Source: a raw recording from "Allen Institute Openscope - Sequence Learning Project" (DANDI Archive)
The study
Head-fixed mice on a running wheel passively watch three 2 s greyscale natural movie clips (A, B, C) while two-photon microscopy images four visual cortical areas at two depths each. It asks whether cortical neurons come to predict a learned sequence, and whether this is common to several areas.

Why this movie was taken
One recording of many, not chosen for what it shows. Awake male mouse 703100 (Cux2-CreERT2;Camk2a-tTA;Ai93), posteromedial visual cortex (PM), 169 µm deep, 53 min into its first recorded A-B-C training session, in the random-order block after 500 A-B-C repeats. GCaMP6f in upper-layer excitatory neurons brightens when a cell fires. Left: fluorescence, fixed contrast. Right: same field as dF/F against each pixel's median in this clip, 0% black to +83% white; flickering speckle is noise. 161 frames, 0-59.58 s, about 0.37 s apart, 4 raw frames averaged each, smoothed; brief events are blurred. Motion-corrected by the authors; pixels 1.21 µm. 2 s stimuli, onsets (s): A 4.8, 18.9, 30.9, 50.9, 54.9, 56.9; B -1.2, 0.8, 2.8, 6.8, 20.9, 26.9, 34.9, 38.9, 40.9, 44.9, 46.9; C 8.8, 12.9, 16.9, 32.9, 36.9; grey 10.8, 14.9, 22.9, 24.9, 28.9, 42.9, 48.9, 52.9, 58.9. Running: 3 s means 13-38 cm/s.

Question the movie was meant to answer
Which cells change in brightness, when, and does this relate to the clips, grey screen or running?

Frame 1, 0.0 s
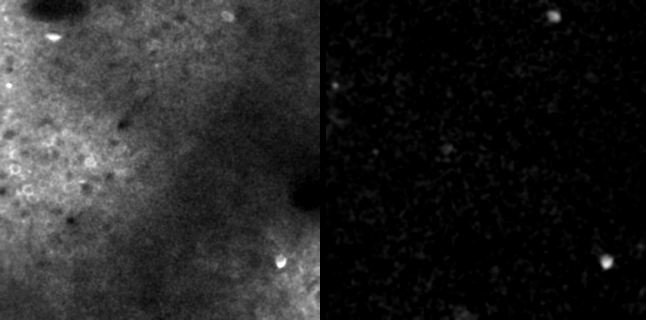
Layer 2/3 excitatory neurons of area PM are seen here in an awake, running mouse. When such a cell spikes, calcium enters through voltage-gated channels and binds GCaMP6f, which brightens within about a tenth of a second and fades over several tenths or more, so each flash reports a recent burst rather than single spikes. GCaMP6f mostly stays out of the nucleus, so resting neurons appear as rings, clearest on the left; large dark gaps are probably blood vessels, and small dark discs are probably unlabelled cells or small vessels in cross-section. Patchy baseline brightness may reflect uneven expression or vessels shading the tissue, so a dim area need not be silent.

PM neurons combine visual input with feedback and running-related signals. After 500 ordered A-B-C repeats, random order tests whether cells follow the clip itself, its expected place in the sequence, or locomotion.

Now, 1.2 s into clip B, activity is sparse: two somata stand well above their clip medians, one near the upper edge and a stronger one at lower right, with a faint small spot at the left edge. The bright body at upper left shows no such rise, so its brightness is sustained rather than a new response. One frame cannot tie the two active cells to B.

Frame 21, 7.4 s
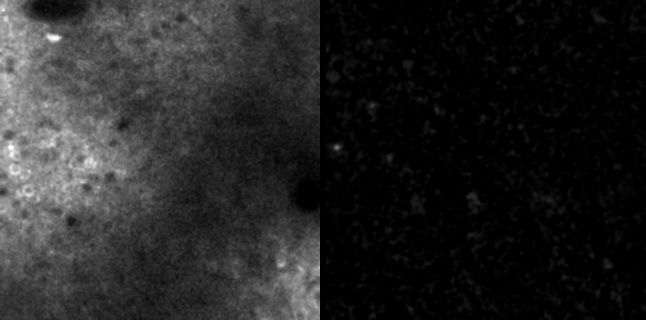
Excitatory PM neurons continue to fire sparsely, and different cells burst at different moments while the tissue as a whole stays steady. The lower-right neuron is the most active. It dims early in the second B, is bright late in that B and again from the middle of the third, and its signal is largest at 4.1 s, 1.3 s into the third B, with a process lit. Low early and high later in B would fit drive by a late part of the clip. It decays to a moderate level 1.2 s into A but brightens again at 6.3 s, so it also fires during A and is not clearly B-specific.

Other cells split B between them. A mid-field soma lights 0.3 s into the second B, more strongly up to 0.6 s into the third, and weakly 0.3 s into the fourth, a possible early-B response. A soma higher in the mid-field lights instead as B ends, at 0.4, 2.6 and 4.5 s. The upper-edge cell active at the start stays moderately lit in several B frames.

A brings a different set in quick succession: a compact upper-mid source at 0.8 s into the clip, an upper-edge soma at 1.5 s and a central soma at 1.9 s, all faded by 7.4 s. This is one presentation, so spontaneous or running-related bursts remain possible.

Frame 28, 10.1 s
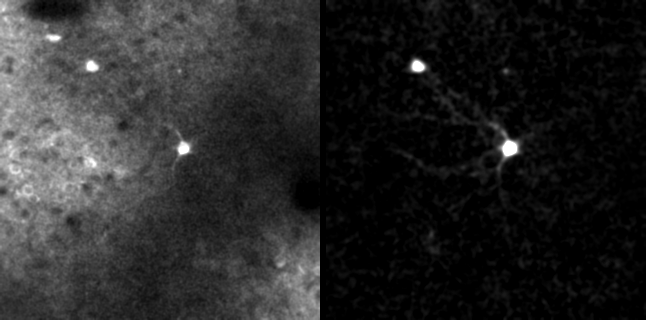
Strong bursts pass from one neuron to another as clip B gives way to C. The lower-right neuron fires hard about 1.4 s into this B, having been near baseline earlier in the clip, then decays through early C to almost nothing at 10.1 s. This repeat strengthens the case for drive late in B.

During C, an upper-left neuron rises by 0.5 s into the clip, peaks near 0.9 s and stays bright. A central neuron joins abruptly at about 1.3 s. These could be responses to different moments of C, but one presentation cannot exclude spontaneous or running-related firing.

Fine processes light up around all three somata, probably as back-propagating spikes open dendritic calcium channels. In the first two neurons they fade within a frame or two while the soma stays bright, consistent with thin dendrites clearing calcium faster. The central cell's branches extending toward the upper-left soma do not show a connection.

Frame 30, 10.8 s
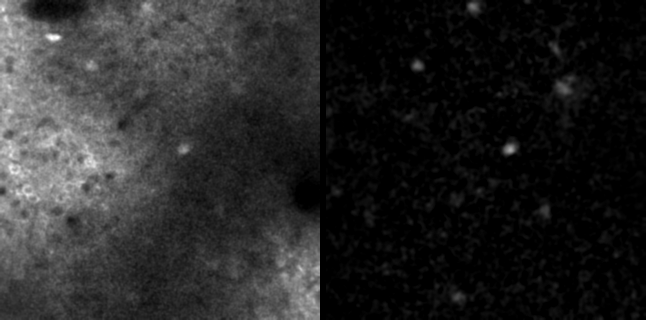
The two neurons that fired during C are past their peaks, and calcium is already being cleared before the grey screen could have any effect. Both begin dimming by 1.6 s into the clip, so neither needed the stimulus to end before it declined; each was probably driven by a limited part of C, or fired a burst unrelated to it. The central neuron's dendrites vanish within one frame while its soma is still strongly lit, repeating the faster dendritic clearance seen earlier. At 10.8 s the central soma has fallen to about half and the upper-left cell, active longer, is dimmer still; whether either has stopped spiking cannot be told yet.

Other neurons take over late in C. A cell at the upper edge bursts strongly at 10.4 s with a weaker one below and to the right of the central cell, and both have declined by 10.8 s. As C ends, a diffuse patch appears at upper right, probably a soma or dendrites partly out of focus, along with a faint spot near the lower edge. Both are too early to credit to grey, given visual delay and GCaMP6f's rise time.

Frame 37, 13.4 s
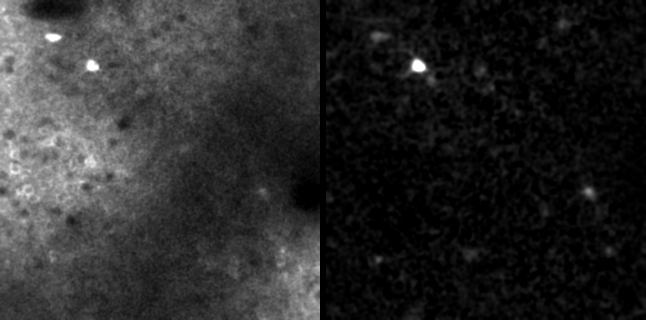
The upper-left neuron that fired in the first C fires hard again at 13.4 s, 0.5 s into the second C, after falling to near baseline in grey. The matching delay, with grey rather than B beforehand, strengthens the case that an early part of C drives it, though two trials cannot exclude coincidence or running.

Grey leaves PM quieter but not silent. The central neuron holds a plateau at about half brightness from 10.8 to 11.5 s and drops to a faint level by 11.9 s. GCaMP6f decay alone would not give a plateau, so the cell probably kept spiking 0.7 s into grey and then stopped. A soma just to its left is weakly active from 11.5 to 12.7 s.

The persistently bright upper-left body also proves able to fire: it begins to rise at 12.3 s and by 12.7 s it and its processes are strongly lit, along with a cell at the lower-right corner. This precedes C, so it is probably spontaneous, running-related or a late response to grey. A thin process lit at 11.9 s, lower left, may be a dendrite or axon whose soma lies out of plane.

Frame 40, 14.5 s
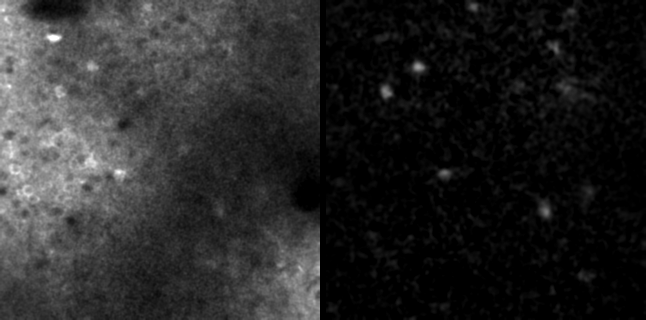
The second clip C is following much the same course as the first. The upper-left neuron stays strongly lit to 0.9 s into C, begins to dim by 1.3 s and is only moderately bright at 1.6 s, so both its rise and its decline fit the earlier trial. This favours drive by an early part of C over a chance burst, although running remains possible. Its short proximal processes are lost while the soma is still bright, again consistent with faster dendritic clearance.

Late C also recruits part of the set seen before. A soma right of centre and lower, in the same place as the one that fired late in the first C, is active from 1.3 to 1.6 s. A faint upper-edge spot and a diffuse upper-right patch also lie where late-C sources lit in the first trial. A late part of C therefore probably drives these cells, each now two for two, although the upper-edge cell is weaker this time. Two somata without a match in the first C join them, one left of centre by 1.3 s and one below and left of the fading neuron at 1.6 s. No mid-field cell matches the earlier central burst with lit dendrites, so that response was either variable or not driven by C.

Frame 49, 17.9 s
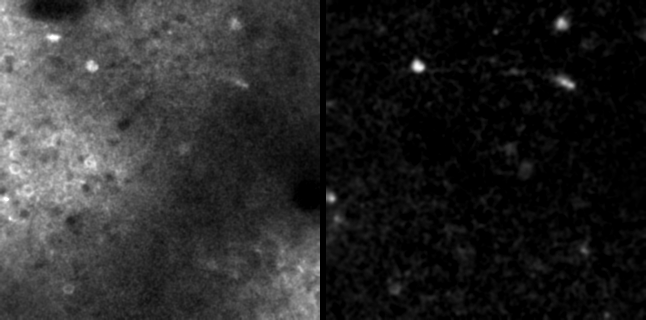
The upper-left neuron fires hard in C for the third time. It is dark 0.2 s into the clip, clearly lit by 0.6 s and strongest at 1.0 s, close to its earlier timing. It responded after B and now twice after grey, so C's early content probably drives it and the preceding clip seems not to be required. The mouse averages only 13 cm/s around this trial, against 38 cm/s around the previous C, so fast running is not needed either.

Grey again left the imaged population sparse, with isolated bursts. The late-C somata had largely faded by 14.9 s. A lower-edge soma flashed at 15.3 s, another left of centre fired strongly at 16.0 s, 1.1 s into grey, and decayed over the next second, and one in the lower field fired at 16.8 s. No clip was on screen, so these are probably spontaneous, running-related or slow responses to grey.

Two further sources are now strong: an upper-edge soma, already faint 0.2 s into C, and an elongated structure where the diffuse upper-right patch had been brightest at 14.9 s. The structure is sharper and earlier in C than that patch, so it may be another source, perhaps a thick dendrite. The faint process reaching leftward from it does not establish a connection with the upper-left neuron.

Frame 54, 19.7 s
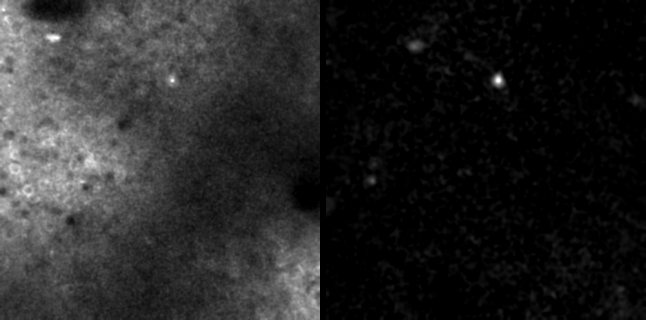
The switch from C to A replaces one small set of active PM neurons with another. The upper-left neuron falls from strong to faint between 1.0 and 1.3 s into C, sooner than in the second C. Its early burst thus recurs in all three trials, but how long it lasts varies.

The late-C set also returns for the third time: the upper-edge soma and the soma right of centre are lit from 1.3 s. The elongated upper-right structure collapses as fast as the upper-left neuron, then a broad patch returns at nearly the same place late in C and lingers 0.1 s into A, which favours two separate sources. Faint processes in the upper-left field light as C ends and are gone by 0.5 s into A.

In the left field, a thin process weakly joined a spot late in C; that soma bursts 0.5 s into A and has mostly decayed 0.3 s later. The compact upper-mid source then lights abruptly at 0.8 s with a faint process, the same place and delay as in the first A. A followed B then and follows C now, so A's own content probably drives it. Its small core could be a soma or a dendrite in cross-section. The left-field cell did not fire in the first A, so its burst needs repeats.

The lower-right neuron shows no strong burst in early A without B beforehand, consistent with its earlier signal there originating largely in late B.

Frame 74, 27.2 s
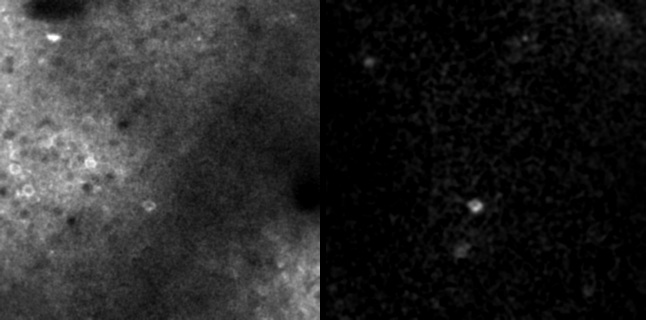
Late A hands over to B through cells that have done the same before. The upper-edge soma fires 1.6 s into A and the central soma beside it from 1.6 to 2.0 s, both matching the first A, so a late part of A probably drives them whether B or C came before. The left-field soma, already active in A, is still lit at 20.9 s.

The lower-right neuron peaks at 22.3 s, 1.4 s into B, the same delay as in the previous B, but only at about a third of the display range. This B followed A, which supports drive by late-B content while showing that the response varies in strength. By 23.5 s, in grey, only a trace remains, as expected once spiking stops and calcium is cleared.

Grey does not silence PM. An upper-left soma fires strongly 0.6 to 0.9 s into grey, dims, and fires again at 25.7 and 26.8 s. A compact source at the upper-right corner peaks with it at 23.8 s, and two lower somata are active. Nothing had changed on screen for the later bursts, so ongoing or running-related activity is likely, though a response to the first grey remains possible.

Now, 0.3 s into B, a central soma glows as a ring around its nucleus, with a weaker neighbour below. The same soma lit within 0.6 s of the start of the four previous full Bs, so a rapid response to early B is the best explanation. Both clip and grey have now come before it.

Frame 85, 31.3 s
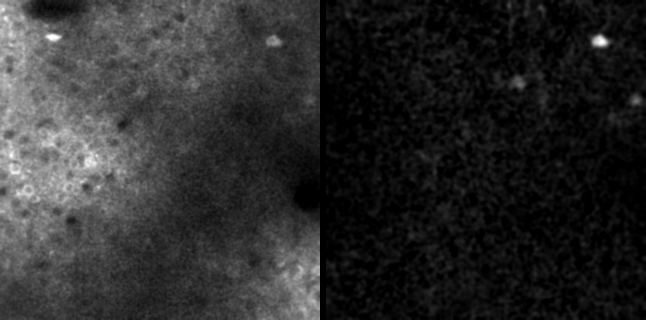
The lower-right neuron fires again late in B, this time after grey. It is moderately lit at 1.0 s, strongest at 1.4 s and already down by 1.8 s, with little left 0.1 s after the screen turns grey. Since its late-B burst has now followed B, A and grey, the current clip probably drives it more than sequence position, though running could still contribute.

An upper-edge neuron, probably the one active in earlier Bs, fires at 1.0 s, weakens, then is strong at 29.0 s. That second burst probably reflects late-B drive, because grey had only just begun. The central ring-shaped soma had already faded by 27.6 s, so its early-B burst was brief, as before. A soma in the upper field right of centre flashed in the middle of the clip, at 0.7 to 1.0 s.

Grey then leaves the field almost empty until a different lower-right soma, near the lower edge, bursts strongly at 30.2 s, 1.3 s into grey, and is faint one frame later. The upper-left soma that fired in the previous grey stays dark, so grey does not drive it every time.

At 0.4 s into A, a compact upper-right soma bursts strongly with two weaker sources, possibly a fast response to A. The left-field soma that fired at 0.5 s in the previous A is not yet lit.

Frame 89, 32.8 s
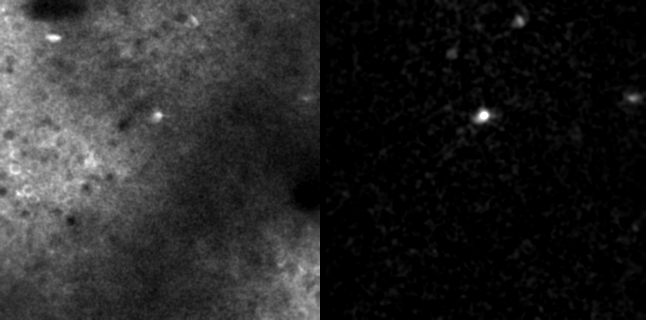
Clip A is driving a relay of brief bursts through PM, with different neurons firing at successive moments. The upper-right soma lit at 0.4 s has faded to about a third by 0.8 s, when the compact upper-mid source and a soma in the lower field, right of centre, burst abruptly; both decay over the next two frames. The upper-mid source has now fired at 0.8 s in three of three As, after B, C and grey, so A's content probably drives it whatever came before. A soma in the upper-left field flashes at 0.8 s; it lies where a soma fired late in the second C and is not the left-field cell that fired at 0.5 s in the previous A, which stays dark. The lower-field burst has no match in the earlier As.

Firing then moves on. The upper-edge neuron rises as a ring by 1.5 s and is fading now, and the central neuron goes from faint at 1.5 s to strong at 1.9 s with faint processes. Both lie exactly where cells fired late in the first two As, and at nearly the same delays. Late A is therefore the likely trigger. C has not yet begun, so these bursts cannot be responses to it, and their recurrence when A was followed by B makes anticipation of C an unlikely explanation. Running could still scale them.

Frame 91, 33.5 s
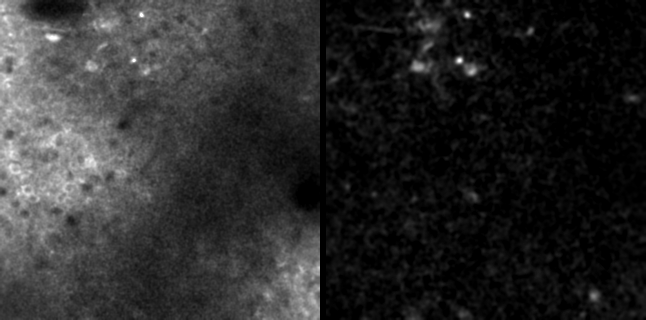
The change from A to C moves firing to a new local group of PM neurons. The central late-A neuron has lost most of its signal by 0.2 s into C and is nearly gone by 0.6 s, so its burst ended around the switch. Its fast decay suggests few further spikes.

By 0.2 s, a compact upper-field source, a weaker soma beside it and a lower-right soma are active, which is early for C to have driven them. At 0.6 s the first two are brighter, joined by the upper-left neuron that fired early in the previous three Cs, still weaker than at 13.4 s, and by an upper-edge spot and several processes. The two compact spots could be ascending dendrites in cross-section.

Some of these processes, left of the upper edge, lit faintly in the same places at about 19.0 s, as C gave way to A. Resting neurons elsewhere in the field keep their sharpness, so a shift of the whole focal plane is not needed to explain the group. Shared activity, perhaps in the branches of one neuron lying mostly out of plane together with its neighbours, is more likely. Early C may drive part of it, but no similar group lit at this moment of the earlier Cs.

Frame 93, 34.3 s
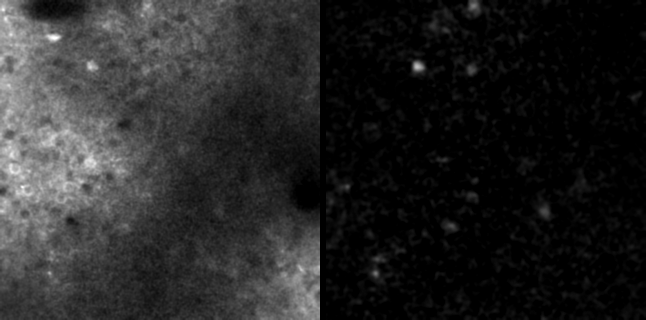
The upper-left neuron fires hard in C for the fourth time, going from modest at 0.6 s to its peak at 1.0 s and dimming by 1.4 s. It has now responded to C after B, grey and A, so C's early content probably drives it whatever came before. Running could still adjust its strength.

The neighbouring sources do not follow it. The compact spot is almost gone by 1.0 s, while the soma beside it fades slowly, and most of the processes also disappear. Thin branches clear calcium sooner than somata, so this is what a brief shared burst would leave behind, while one soma goes on firing.

Firing then passes to the late-C set. By 1.4 s an upper-edge soma and a soma right of centre are active, both in the places where they lit late in the three earlier Cs. Four of four trials, after three different contexts, make a late part of C the likely trigger. A soma in the lower field, left of centre, flashes at 1.0 s and fades, and a lower-left spot lights at 1.4 s; neither has a clear counterpart in the earlier Cs.

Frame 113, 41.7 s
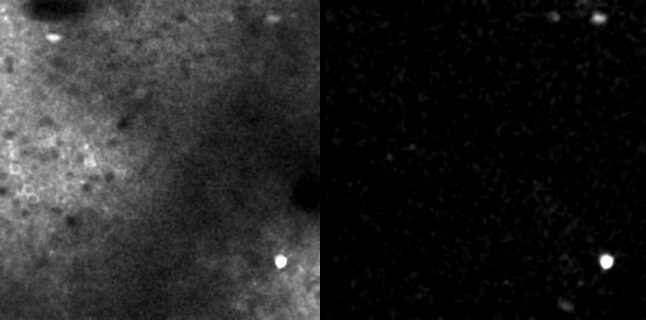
The upper-left neuron fires in C for the fifth time, strongest 0.7 s into the clip and still strong at 1.1 s, which further supports drive by C's early content. The upper-edge and right-of-centre late-C somata follow at 1.5 s, also for the fifth time. A central neuron bursts at 1.1 s with a dendrite lit toward the upper left, in the same place as the cell that burst in the first C. Both of those Cs followed B, the trained transition, and it stayed near baseline in the three Cs after grey or A. Learned context might gate it, but two bursts are too few to exclude chance or running.

The lower-right neuron varies widely from one B to the next. It reaches only a faint ring late in the first of these Bs, then is saturated from 1.3 s into the second. Its bright area shrinks 0.4 s into the third B and grows again by 0.8 s, so it is spiking afresh early in B rather than only decaying.

The mid-field late-B soma lights 1.6 to 1.7 s into both completed Bs, after C as well as after A-C transitions earlier in the minute. A soma left of centre bursts with lit processes as the first of these Bs ends and returns weakly late in the second; it also fired late in the second C, so it is not B-only. An upper-right-edge soma has been active since 41.3 s.

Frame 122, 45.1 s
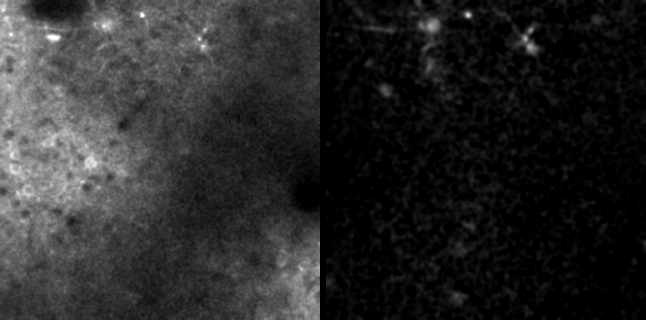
The lower-right neuron ends another late-B burst as grey begins. Its bright area is largest at 42.1 s, 1.2 s into B, with processes lit, so it fired freshly in this B rather than simply carrying over from the previous one. It is smaller 0.3 s into grey and a faint ring by 1.0 s, consistent with spiking stopping around the switch and calcium being cleared. The mid-field late-B soma fires at 42.5 s on its usual schedule. A different soma, left of centre, also flashes then and has no counterpart in earlier Bs.

Grey again fails to silence PM. The upper-left soma that fired in grey from 23.5 to 26.8 s bursts again, peaking at 43.6 s, 0.7 s into grey, with processes lit, and then fades. It has not been seen firing strongly under any clip, which makes a link with grey, or with the end of a clip, worth considering.

By 44.7 s, before B, several upper-field processes and compact spots light together. At 45.1 s one source shows radiating branches, probably proximal dendrites. Some of these processes lit together before, at about 33.5 s early in C. Because this began in grey, B did not start it. Resting neurons elsewhere keep their sharpness, so shared activity is more likely than a focus shift; running or arousal could drive it.

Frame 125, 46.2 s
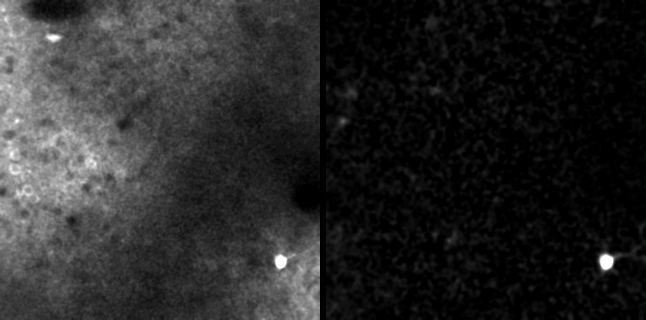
The lower-right neuron fires its late-B burst again, this time from a quiet start. It shows no signal above its clip median 0.9 s into B, yet by 1.3 s its soma is saturated and a thin process, probably a proximal dendrite, is lit. Grey came first and no earlier signal remained, so this must be new spiking rather than calcium carried over from another clip. The timing is close to earlier Bs, which again favours drive by a particular moment of the clip over sequence position. Running could still scale the burst.

The upper-field activity collapses between 0.2 and 0.5 s into B, leaving mainly one diffuse remnant, and the population is nearly silent at 0.9 s. Thin dendrites clear calcium quickly, so a brief shared burst would end this way, and the resting neurons around them do not change in sharpness as a shift of the focal plane would require. The branches may belong to one or two cells lying mostly out of plane. Early B recruits no strong new response here; even the central soma that usually fires in the first half second of B stays faint. Two weak left-edge sources appear at 46.2 s.

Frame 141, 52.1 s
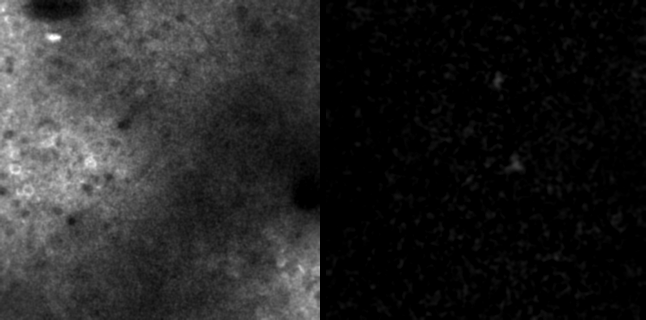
The lower-right neuron fires twice around the end of B, the second time in grey. It dims through the first 0.8 s of the second B, then saturates at 1.5 s with a process lit, its usual late-B burst. The bright area shrinks by 0.3 s into grey, then grows again with a process lit at 0.6 to 1.0 s, so this is fresh spiking rather than slow decay. It then fades to a moderate level as A begins and is gone 1.2 s into A. An earlier B pair left only a faint ring 1.0 s into grey, so repeating B does not reliably produce the extra burst. Running, arousal or recurrent excitation could.

Other cells keep their places in B. The central early-B soma lights with a process at 0.4 s, and the mid-field late-B soma at 1.5 to 1.9 s. The upper-left soma that fired in earlier greys is active from 49.9 s and peaks at 50.3 s, 1.4 s into grey. The lower-field spots at 51.0 s are too early to credit to A.

A then starts its relay. The compact upper-mid source begins to rise at 0.5 s and is strong at 0.9 s, for the fourth A of four, and only its weak remnant is left at 52.1 s beside a faint central source.

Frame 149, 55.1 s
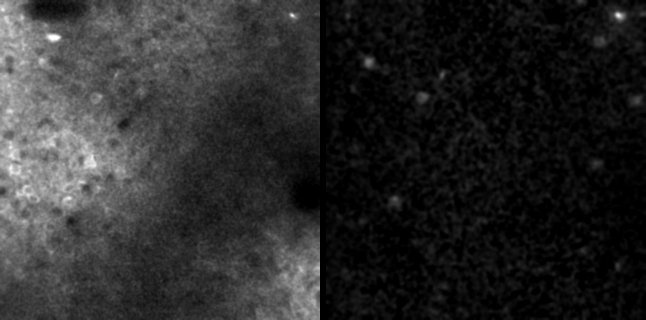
Late A again recruits the upper-edge soma. It flashes as a ring 1.6 s into the clip, matching its place and delay in all three earlier As, so a late part of A very probably drives it. The central late-A neuron rises with it and is brightest at 2.0 s, as the screen turns grey. By 0.3 s into grey the first is dark and the second faint, consistent with brief bursts.

A lower-left soma is then saturated, with a weaker one in the lower field. Neither showed any signal at 52.9 s, so both began firing around the switch, from the last moments of A or its offset, and both dim over the next second as calcium is cleared.

The upper-left soma that fired in earlier greys peaks 0.7 s into grey, dips, rises again at 54.4 s and stays lit past 55 s, so it probably fired repeatedly without a clip. It has now been strongly active in five grey presentations, after A, B and grey, but stayed dark in three others, including both that followed C. A response to grey or to clip offset is plausible, but not reliable.

A compact upper-right-corner source brightens now, 0.2 s into A, but was already faint in grey, so A did not start it.

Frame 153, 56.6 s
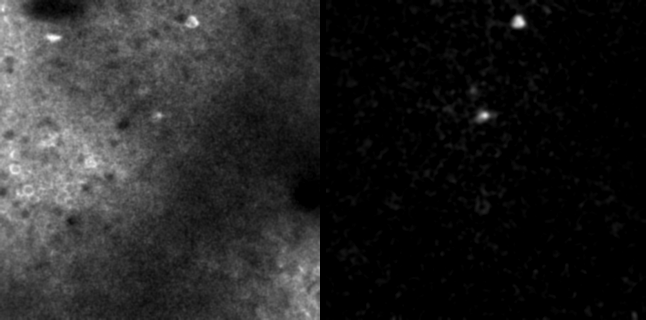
Clip A drives its relay of PM neurons again, in the same order as before. The corner source and the upper-left soma that were active in grey fade by 0.6 s into A, just as the compact upper-mid source lights up. It stays bright at 1.0 s and is gone by 1.3 s, bracketing the 0.8 s delay of the earlier As, so its response to A's content is now five for five.

The upper-edge neuron then rises as a ring at 1.3 s and is strong at 1.7 s. The central neuron appears abruptly beside a short lit process, probably a proximal dendrite. Both late-A bursts have occurred in every A so far. The first A followed B, the second followed C and the last three followed grey, so the relay does not depend on what came before; the ordinary A-after-C transition of training is not required. Running remains a possible influence on strength.

A left-field soma flashes only at 1.3 s, and most other excitatory neurons stay quiet.

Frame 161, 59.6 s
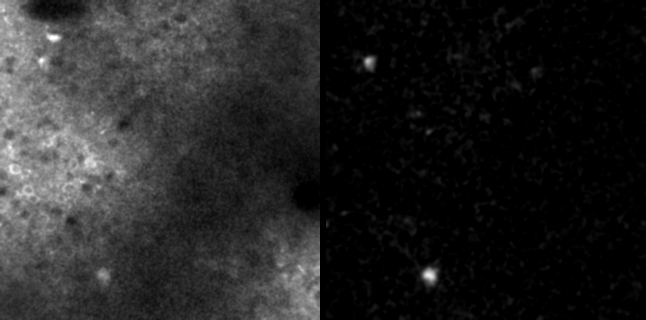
Clip A drives the same relay when it directly follows another A, so the responses survive immediate repetition. The compact upper-mid source is strong at 0.8 s and nearly gone by 1.2 s. The upper-edge neuron, almost dark early in this A, fires even harder at 1.6 s, which must be new spiking. The central late-A neuron starts weakly at 1.6 s and is strong at 1.9 s, its usual place in the sequence. All three have now fired in six of six As, after B, C, grey and A. Running could still scale these bursts.

A left-field soma also bursts at 0.8 s, and an adjoining soma with lit processes probably joins at 1.2 s, then fades sooner. Neither belongs to the regular relay.

In grey, a lower-left soma lights with a long process, probably a dendrite, at 0.3 s. By 0.7 s the soma is brighter but the process is fading, consistent with continued spiking and faster dendritic clearance. The upper-left soma that fired in five earlier greys then lights, 0.7 s after onset, making six of nine. The lower-left soma also fired in greys after B and after A earlier in the minute. A response to grey or to clip offset is plausible for both, but the missed greys leave spontaneous or running-related firing open.

